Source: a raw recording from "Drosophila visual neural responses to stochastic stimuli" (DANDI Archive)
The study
The authors image neurons of the motion-detection circuit in the optic lobe of living Drosophila by two-photon microscopy during visual stimulation. They alter ion channel expression in single cell types to ask how input timing bears on the speed tuning of motion detection.

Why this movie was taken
It is one recording of many, from a female labelled T4T5_GC6f_Slo, apparently a genetic control carrying the slowpoke (potassium channel) overexpression transgene with no target cell type. Direction-selective T4 (light edges) and T5 (dark edges) cells express GCaMP6f, brighter when calcium rises. Left: fluorescence, fixed contrast. Right: dF/F against each pixel's 25th percentile in this clip, -44.1% (black) to +920.6% (white), dim pixels damped. The clip covers 0 to 59.69 s, only raw frames 1-780 of 12762, four averaged per frame (about 0.31 s), assuming 13 Hz; the series header says 3 Hz, taken to be an error. Smoothed by 1 px, enlarged 2x. Stored frames appear already motion-corrected, so black margins and jumps can occur; bleaching is uncorrected. Stripes or uniform flicker are probably stray stimulus light. Scale, orientation and the stimulus shown are not recorded. The clip was not chosen for its content and may be uneventful.

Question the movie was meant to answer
How does calcium in T4 and T5 cells behave over time and space during a visual stimulus session in this control fly?

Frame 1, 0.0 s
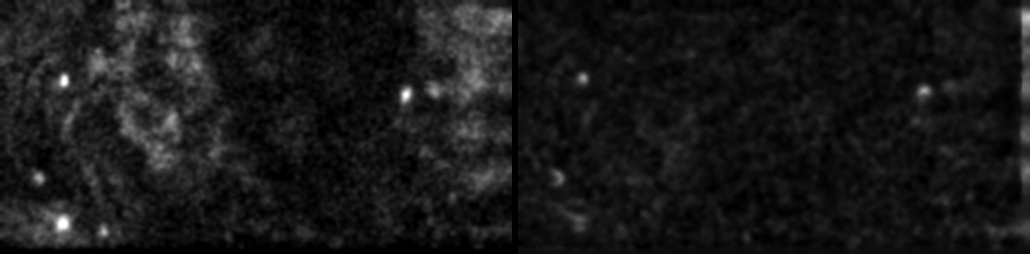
T4 and T5 cells are the first strongly direction-selective neurons in the fly's motion pathway. In other work, T4 dendrites in the medulla compare light-edge signals from neighbouring columns, while T5 dendrites in the lobula do the same for dark edges. Their inputs differ in delay, so motion in the preferred direction drives calcium entry best, and the axons carry that signal into four direction-specific lobula plate layers. Slowpoke, a calcium-activated potassium channel, can reshape how quickly a neuron responds. Here its transgene apparently has no target cell, so this fly should show the circuit's normal timing against which altered inputs are compared.

At this moment the population looks close to rest. GCaMP6f gives dim, mottled signal in patches that are probably tangled T4/T5 neurites, separated by a darker zone with little labelled tissue, and dF/F is almost flat across them. A few compact bright spots could be cell bodies, neurites cut end-on or autofluorescent material. Their dF/F is modestly raised, but the crescent shape of one suggests slight tissue displacement rather than calcium entry, as does the raised strip at the image margin. No layer can be assigned confidently, and resting cells cannot yet be told from unstimulated ones.

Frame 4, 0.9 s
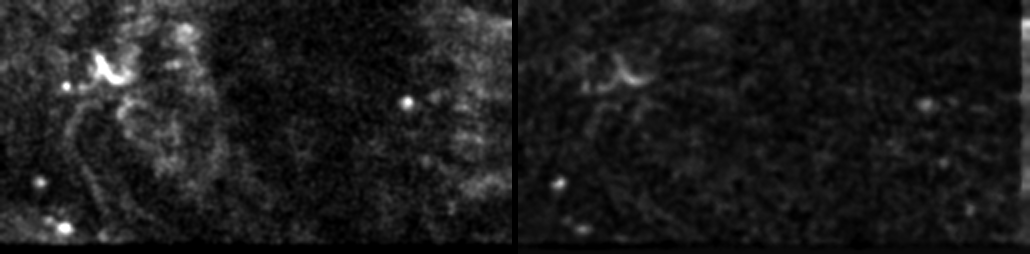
A single stretch of labelled neurite at the edge of one T4/T5 patch fills with calcium, while the rest of the population stays near rest. It begins as a faint smudge, shows as a short streak by 0.3 s, and by 0.9 s is a bright, branched, curved process at more than twice its baseline, with a farther process beside it roughly doubled. Calcium entering a few co-tuned cells through voltage-gated channels could build up this quickly, and GCaMP6f could follow it.

Tissue movement is the weaker explanation. The compact spots shift slightly and thin arcs nearby sharpen and fade, so the brain is moving a little. Yet the spots keep almost the same brightness while the process climbs steadily, which a change of depth alone would not easily produce. Some defocus may still shape the outline. The other labelled patch, across the dark zone, shows no matching rise, so this is a local response or spontaneous activity and not a population-wide one.

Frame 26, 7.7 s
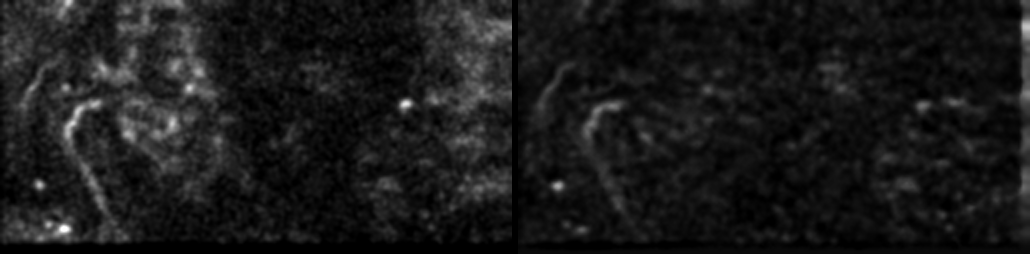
Activity moves on to a different set of T4/T5 neurites, probably through calcium entry, while slow focal drift runs underneath. The branched process peaks near 1.2 s together with a short neurite beside it, fades by about 3.5 s, partly returns around 6.5 s and is near baseline by 7.7 s. The compact spots also dim over the first few seconds, and the one beside the other patch recovers with the branched process, so part of that slow fade and return is focus.

The later change is quicker and goes against the spots. A ring-like group inside the patch brightens modestly at 7.4 s, and a long hooked neurite or fibre bundle more than doubles between 6.8 and 7.7 s, while the distant spot dims slightly. By 7.7 s a group in the dark zone and another at the other patch's edge have also begun to rise. A staggered rise in separate places fits successive excitation better than one change of depth, though a movement that brought several fibres into view together is not excluded.

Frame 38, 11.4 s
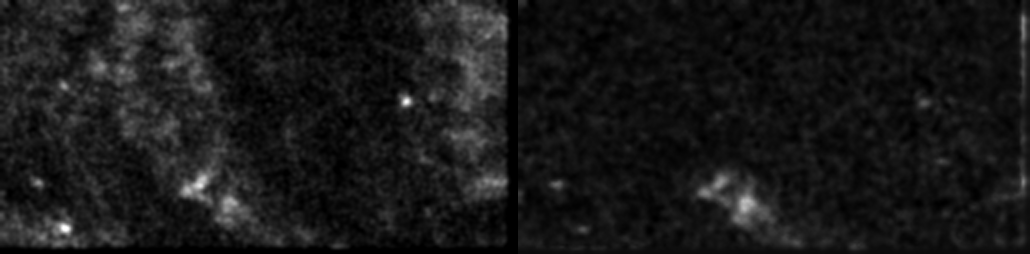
A calcium wave enters a group of neighbouring T4/T5 neurites, the clip's clearest response so far. A faint glow at the margin beyond the patch's lower tip appears at 10.8 s, brightens to over three times baseline by 11.1 s, and halves by 11.4 s as two adjoining clumps at the tip flare with a fainter tail. The compact spots stay nearly in place and the rest of both patches stays near baseline, so calcium entry is passing from the margin into the tip. Because the lobula plate and its inputs map visual space, an edge crossing successive receptive fields could recruit neighbours this way; spontaneous activity could too.

Earlier, the hooked process fades by about 9 s, just after weak signals peak in the dark zone and at the other patch's edge near 8.0 to 8.3 s. One small varicosity-like spot then brightens on the flank facing the dark zone from about 9 to 10.5 s. These are small local events, and faint parallel strands sharpening at 9.5 s show that focus still shifts somewhat.

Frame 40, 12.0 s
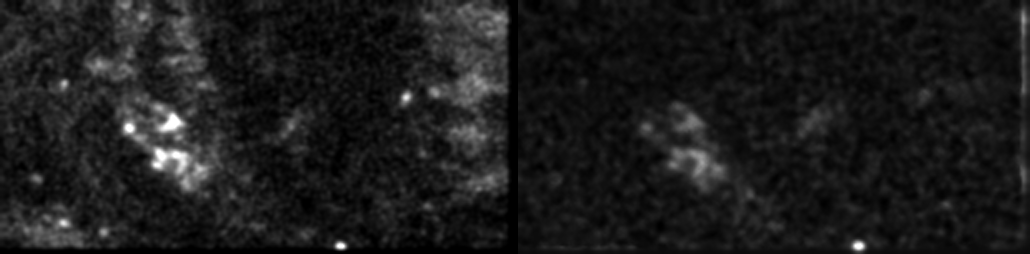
Calcium activity now passes from one group of T4/T5 neurites to the next, which strengthens the case for a real response. The tip clumps bright at 11.4 s weaken by 11.7 s and are nearly gone by 12.0 s. Meanwhile their neighbours light up farther along the same patch, first as one joined mass and then as two groups with raised dF/F. The compact spot beside the other patch barely moves, so a sideways shift of the brain cannot explain this advance.

Because these neuropils map visual space, an edge crossing successive receptive fields would recruit neighbouring columns in this order, and GCaMP6f decays quickly enough for the tip to dim behind it. Without the stimulus record, this remains an inference.

At 12.0 s a faint streak with raised dF/F also appears in the dark zone, perhaps connecting neurites of active cells. Some focal drift may still contribute, and the intense spot at the lower margin could be tissue entering view. The other patch shows no comparable rise.

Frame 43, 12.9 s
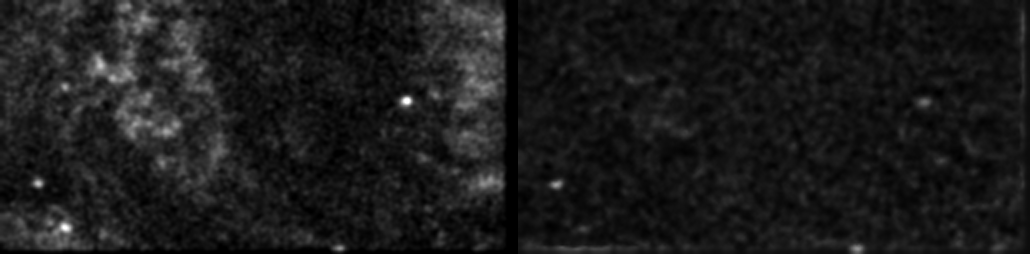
The T4/T5 calcium wave takes further steps along the patch and wanes as it goes, which supports a brief, travelling response. At 12.3 s the first of the two active groups has already dimmed, while the second peaks at about two and a half times baseline and a short neurite on its far side lights up. By 12.9 s the second group is fading, although its ring-like outline remains faintly visible in place, so these neurites have largely not left the focal plane. Calcium is more likely being pumped out or sequestered as excitation ends, and a fall over about 0.6 s suits GCaMP6f's kinetics.

The wave has probably not stopped. By 12.9 s the branched process seen at the start of the clip, which lies next along the path, has begun a small rise. The recruitment order, margin to tip to far group, still fits an edge crossing neighbouring receptive fields. The dark-zone streak fades early, by 12.3 s, alongside the first group. The lower-margin spot outlasts the bright part of the wave, dimming only by 12.9 s, so it probably has a separate cause.

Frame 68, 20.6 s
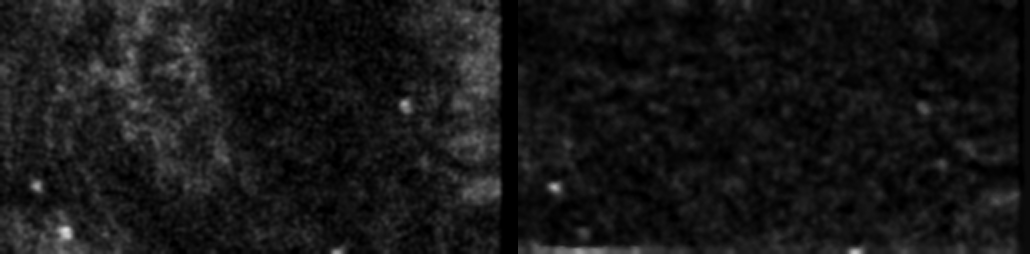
The first wave reaches its last neurites and the T4/T5 population then goes quiet. The ring-like group fades through about 14 s as residual calcium clears, while the branched process beside it brightens to about 75% above baseline at 13.5 s and a neurite farther along roughly doubles at 13.8 s. Both are back near rest by about 15 s. This order extends the inward run that began at the margin, and the distant spot changes little meanwhile, so calcium entry explains the curved process better than its passing through focus, though focus probably sharpens its outline.

From about 15.4 to 20.6 s no group in the patch lights up, even briefly. Faint parallel strands reappear around 16.6 to 18.2 s with almost no dF/F, and by 20.6 s the spot near the other patch is dimmer and blurred, which is slow focal drift. The lower-margin spot fades and returns without any wave, supporting its separate cause. Whether the stimulus is absent or simply ineffective for these cells cannot be told.

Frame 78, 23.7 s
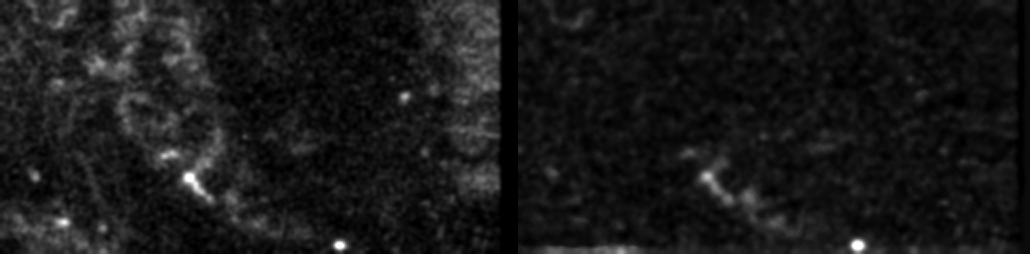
A second calcium wave recruits T4/T5 neurites in the same order as the first, about 12 s later. From 20.6 to 22.2 s the labelled tissue stays near baseline; then a faint group beside the patch's lower tip appears at the margin at 22.8 s, becomes a compact clump at more than three times baseline by 23.1 s, and dims to a weak tail by 23.7 s. By then a node and short process nearer the patch have lit up. The margin spot stays put throughout, so sideways displacement cannot explain the advance.

The first wave also began at this margin group and passed into the tip within about 0.6 s. A repeated edge crossing the same receptive fields could produce both, but two events do not establish a stimulus period.

Focus still contributes: at 23.7 s ring-like outlines sharpen across the patch with little dF/F, and the distant compact spot dims. The margin spot brightened by 21.2 s, before the wave, so it remains separate.

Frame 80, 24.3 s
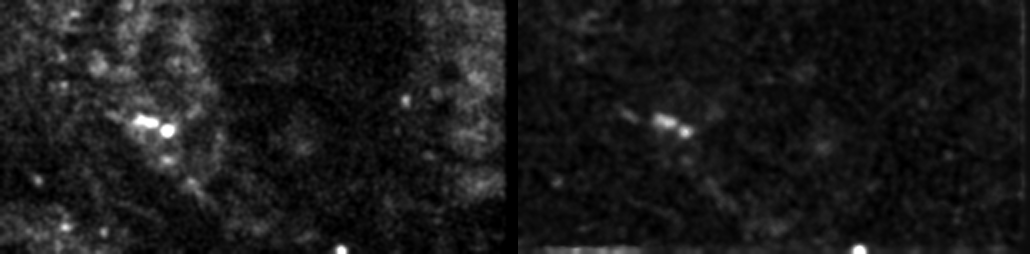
The second calcium wave keeps advancing through the T4/T5 neurites, with each group lighting and dimming roughly in place. The node that led at 23.7 s weakens at 24.0 s and is faint by 24.3 s. The next group inward, already faintly active, peaks at 24.0 s and then fades. Weak spots just beyond it become the brightest group by 24.3 s, with strongly raised dF/F. The distant compact spot shifts only slightly, far less than the wave advances, so sequential calcium entry explains this better than moving tissue.

The dimming behind the front over about 0.6 s suggests that each group is excited only briefly, then clears its calcium. The repeated order strengthens the idea of an edge crossing neighbouring receptive fields, though its polarity, and hence T4 versus T5, cannot be read here. Faint dF/F in the dark zone again accompanies the wave, possibly from connected neurites. The other patch shows no matching rise, so recruitment remains local.

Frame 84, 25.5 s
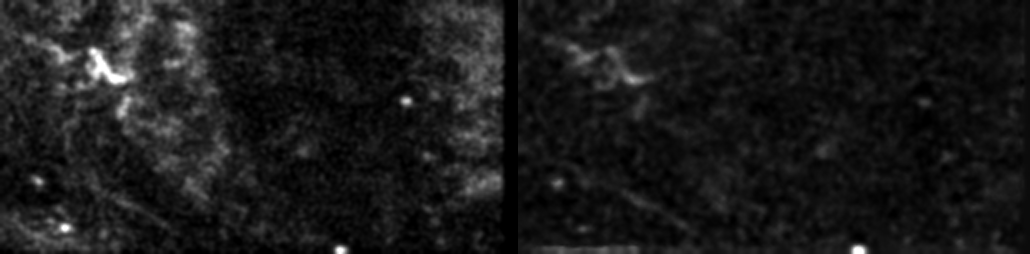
The T4/T5 wave continues beyond the second group into the neurites at the patch's far side. The group brightest at 24.3 s loses most of its signal by 24.6 s, and a small residual spot fades by 25.5 s. Just ahead of it, a short neurite peaks at 25.2 s and dims, the branched process brightens from 24.9 s to about two and a half times baseline at 25.5 s, and another process farther along reaches three times baseline. This staggered rise and fall, with the distant spot nearly still, is calcium entering successive neurites, as an edge crossing neighbouring receptive fields would produce.

The branched process and its short neighbour are the same pair that lit up near 1.2 s, about 24 s before, and the first wave reached them more weakly about 12 s before. Such regular returns point to a repeated drive more than to chance spontaneous activity. A thin strand outside the patch becomes clearer both times, so it may be an active fibre, though some focal drift cannot be excluded. The other patch still shows no matching rise.

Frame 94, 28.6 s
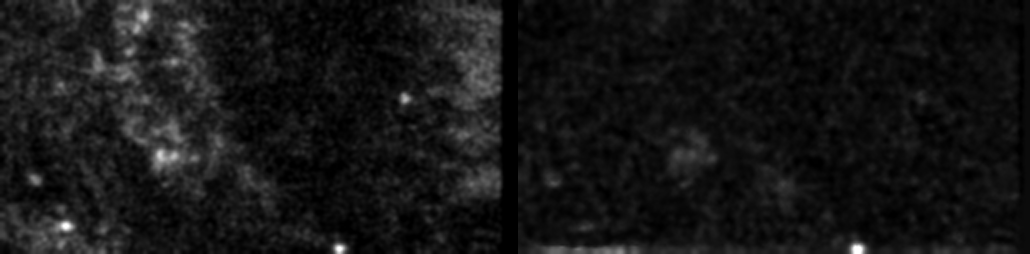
The second T4/T5 wave dies out, and a weaker calcium event then begins in a different place. The branched process dims by 26.5 s, and dF/F across the patch is close to baseline by 27.1 s. Calcium clearance explains this best; the thin strand outside the patch fades at about the same time, so it may share the activity or lose focus.

By 27.7 s neurites near the patch's lower tip, on the side facing the dark zone, light up weakly. They dim at 28.0 s, and by 28.6 s only a faint residue remains there while a group farther inside the patch more than doubles its signal. The distant compact spot barely moves, which favours calcium entry over displacement.

This event does not repeat the two earlier waves: the margin group where they entered stays quiet, and only two neighbouring groups take part, so a direction of travel cannot be read. Starting about 5 s after the second wave, it is probably a different part of the stimulus and says little against a 12 s repeat of the waves themselves. The other patch stays without a clear response.

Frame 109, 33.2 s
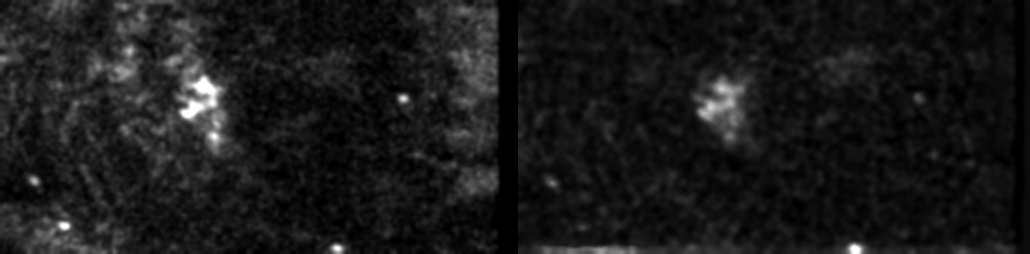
A strong calcium wave starts on the flank of the patch facing the dark zone, and it runs toward the lower tip, opposite to the first two. The inner group of the weaker event dims at 29.5 s and rises once more near 30.5 s. The hooked process then more than doubles at 31.4 s with parallel strands beside it. Spots high on the flank brighten at 31.7 s, the middle flank stays modestly raised from 32.0 to 32.9 s with a weak dark-zone group, and at 33.2 s a tight cluster there jumps to about four times baseline, with a weaker trail toward the tip.

An edge moving the opposite way could produce this order through T4/T5 cells with a different preferred direction. The hooked process and the same dark-zone group last rose together about 24 s earlier, which suggests repeated drive. Focus also shifts: the distant spot dims at 31.7 s and recovers by 33.2 s, so the early spots are less certain than the later cluster, which intensifies as the spot returns. The other patch stays quiet.

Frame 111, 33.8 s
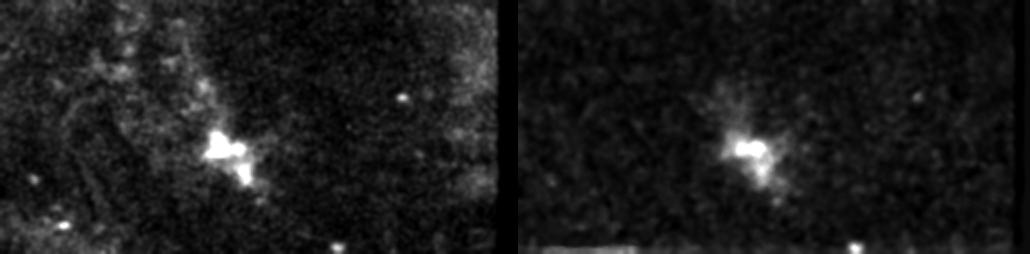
The fourth T4/T5 calcium event clearly runs toward the patch's lower tip, opposite to the earlier waves. At 33.5 s a compact group just tipward of the 33.2 s cluster flares within one frame, while that cluster stays active but weaker. By 33.8 s the older cluster keeps only a faint haze, the compact group reaches about six times baseline, the strongest signal so far, and neurites beyond it toward the tip have joined in. The distant spot hardly moves, so calcium is entering successive neurites.

This wave uses a different set of neurites. It travels along the flank facing the dark zone, which the two inward waves left almost unlit, while the inner groups that carried those waves now stay near baseline. Opposite directions therefore run side by side, as expected if the two bands belong to neighbouring lobula plate layers; in other work adjacent layers hold T4/T5 terminals with opposite preferred directions [PMC5582866]. The layers themselves are not identified here. The dark-zone group lit at 33.2 s has faded, while a faint signal nearer the active group peaks at 33.8 s, perhaps connected neurites or scattered light. The other patch remains quiet.

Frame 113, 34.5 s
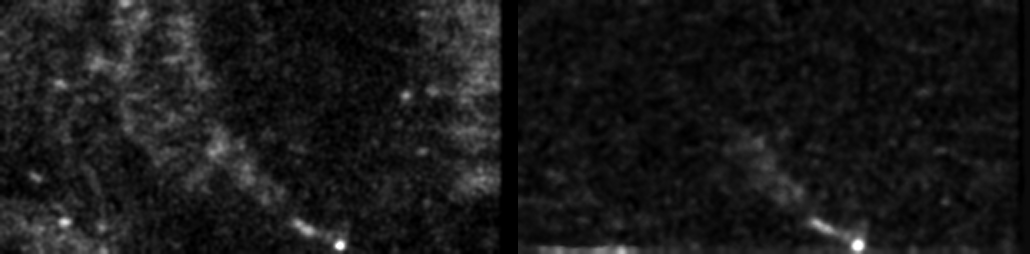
The reversed T4/T5 wave passes the patch's lower tip and runs on toward the margin, which confirms its order. By 34.2 s the compact group has lost part of its dF/F, while neurites nearer the tip carry a mottled signal. By 34.5 s the group keeps only a haze, slightly stronger on the tipward side, as expected if these cells were excited last and are still clearing calcium. This fall over about 0.6 s resembles the earlier waves.

At 34.5 s a slender process beyond the tip rises to more than three times baseline within about one frame, reaching toward the margin spot. It lies on the wave's path and lights just when the advancing front should reach it, so it is most likely the next neurite to fill with calcium. Small spots beside the distant one also change then, so focus shifts a little as well. If the process joins the margin spot, that spot may be part of a labelled neurite, but its brightness outside the waves still argues for a separate cause.

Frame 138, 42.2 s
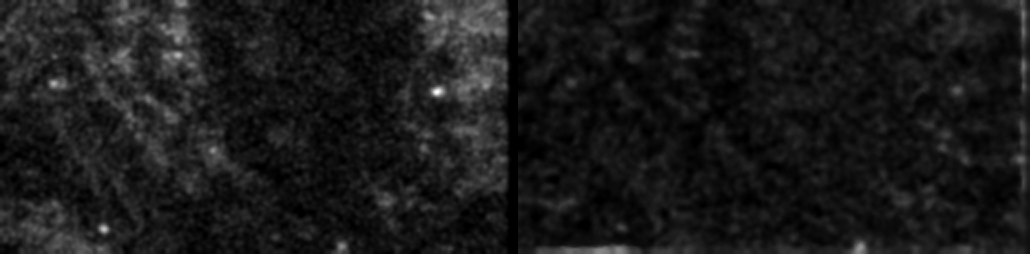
The reversed wave ends at the margin, and the T4/T5 neurites then stay at rest. The slender process beyond the tip is still bright at 34.8 s, when a group beside it at the margin gives a small rise, and both are almost gone by 35.7 s, as expected for a short calcium transient. The small spots revealed at 34.5 s are still largely in place then, so the focal plane had changed little.

No wave follows between about 35.7 and 42.2 s, even a one-frame one. The inward waves began near 10.8 and 22.8 s, so a third might have been expected near 34.8 s; only the tail of the reversed wave reached the margin at that time, and nothing ran inward. The margin spot stays bright through 40.9 s without any wave and dims only by 42.2 s, as the distant spot sharpens and strands reappear beside the patch. Its brightness therefore probably follows focus more than visual drive. Ring-like outlines sharpen around 36.9 to 38.2 s with almost no dF/F, again fitting focal drift. The cells are probably not being effectively stimulated in this stretch.

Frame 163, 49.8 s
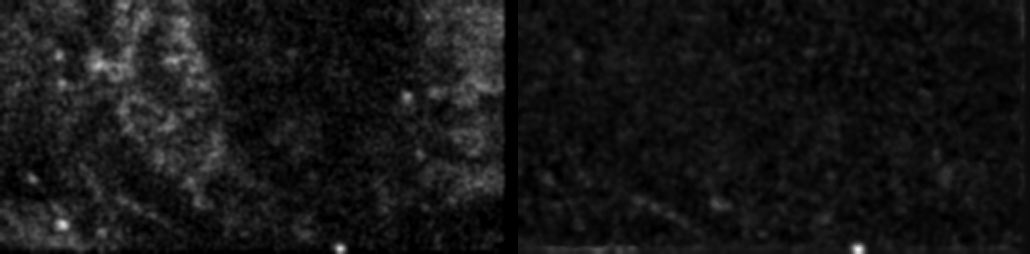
A second reversed calcium wave sweeps T4/T5 neurites from the flank facing the dark zone to the tip and out to the margin, about 12 s after the first. The tissue is near baseline through 44.9 s. At 45.2 s the middle flank almost doubles, with a dark-zone group that peaks at 45.5 s; at 46.2 s an elongated group at the tip is active, at 46.5 s the process beyond it, and by 47.1 s only a faint rise is left at the margin. The distant spots barely move, and each group dims behind the front, favouring calcium entry and clearance. The inner groups used by the inward waves stay near baseline, so the same band carries this direction again, more weakly than before.

The branched process on the patch's far side also brightens at 45.2 s, then more clearly from 48.3 to 49.2 s with the short neurite beside it, and dims by 49.8 s. This second rise comes about 24 s after the pair lit at 25.2 to 25.5 s. Focus may help, since the process was visible from 44.6 s, but its brief rise suggests added calcium. The other patch shows no clear response.

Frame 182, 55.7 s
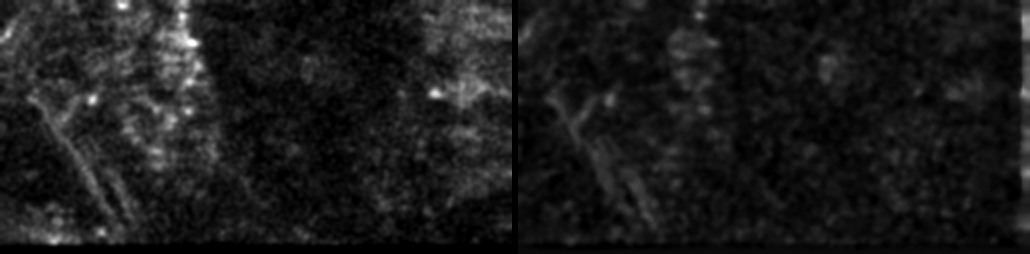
The same small group of T4/T5 neurites, well inside the patch, takes up calcium twice about 3 s apart, and activity then appears on the flank facing the dark zone. The group's ring-like outline flares at 51.7 s, with a weak signal near the tip's dark-zone side, fades to a faint outline by 53.8 s and flares again at 54.8 s. It stays visible between flares, so these neurites never left focus, and calcium rising and clearing explains the change better. Neighbouring inner neurites flared at 28.6 and 30.5 s, about 24 s earlier, also after a weak signal near the tip, so the pair is probably part of a repeated drive and less likely spontaneous.

By 55.7 s the ring dims while varicosity-like spots light up along the upper flank, with a dark-zone group that was also active alongside the reversed waves. No direction of travel can be read yet. A forked process and parallel strands brighten at the same moment, about 24 s after the hooked process and strands did, so calcium probably contributes to them, together with focal drift. The margin spot disappears by 50.8 s without a wave, probably as tissue shifts out of view. The other patch shows at most a weak rise.

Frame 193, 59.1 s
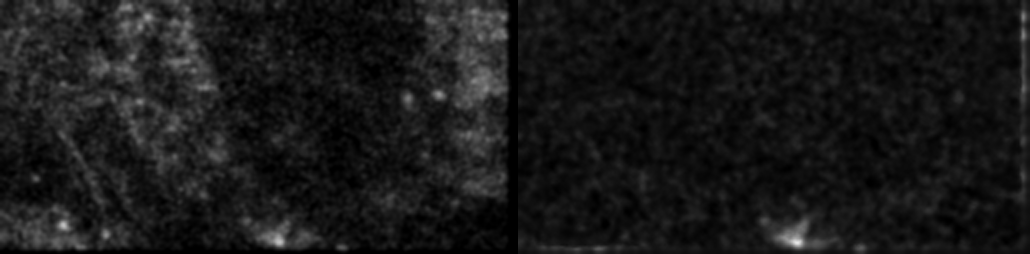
The T4/T5 neurites on the flank facing the dark zone stay active until about 57 s, with weak progress toward the tip, and a new wave then enters from the margin. At 56.0 to 56.3 s the flank's varicosity-like spots are bright, and a compact dark-zone group peaks at about three times baseline, consistent with connected neurites sharing the excitation. At 56.6 s a small group at the other patch's edge more than doubles, its clearest response. At 57.2 s a short neurite nearer the tip brightens, so the flank's order is probably tipward. The hooked process and strands are bright at the same time, as they were about 24 s earlier.

Between 57.2 and 57.8 s dF/F drops across the flank, the hooked process and the other patch's edge together, which could be the end of a shared drive or a focal shift.

By 59.1 s a bright, branched structure has appeared at the margin beyond the tip, rising from a faint glow at 58.8 s to more than four times baseline. The inward waves both began at this group, so it is most likely the start of another.

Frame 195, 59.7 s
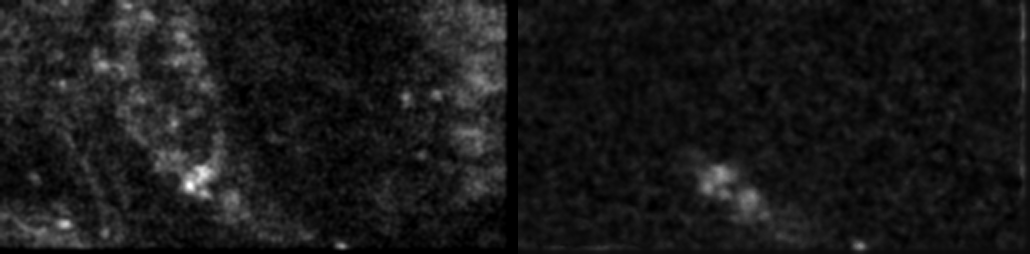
A third inward T4/T5 calcium wave runs from the margin past the patch's lower tip. The branched margin group at 59.1 s gives way by 59.4 s to an elongated active group reaching toward the tip. By 59.7 s the marginward part has dimmed, and neurites at the tip form a bright clump at nearly four times baseline. The distant spots barely move, so this is calcium passing between neurites. Sharper ring outlines and a fading outer strand show that focus still shifts somewhat.

Inward waves began near 10.8, 22.8 and 58.8 s, and reversed waves, started on the dark-zone flank, near 33.2 and 45.2 s. The reversed ones reached the tip and margin at about 34.5 to 34.8 and 46.5 to 47.1 s, so a wave engages the margin end of the patch roughly every 12 s. A repeating stimulus that sends an edge one way, then the other, would give this order, though no stimulus record confirms it. Each direction keeps to its own band of neurites, as separate direction-tuned populations would. The other patch remains quiet, and the clip ends mid-wave.

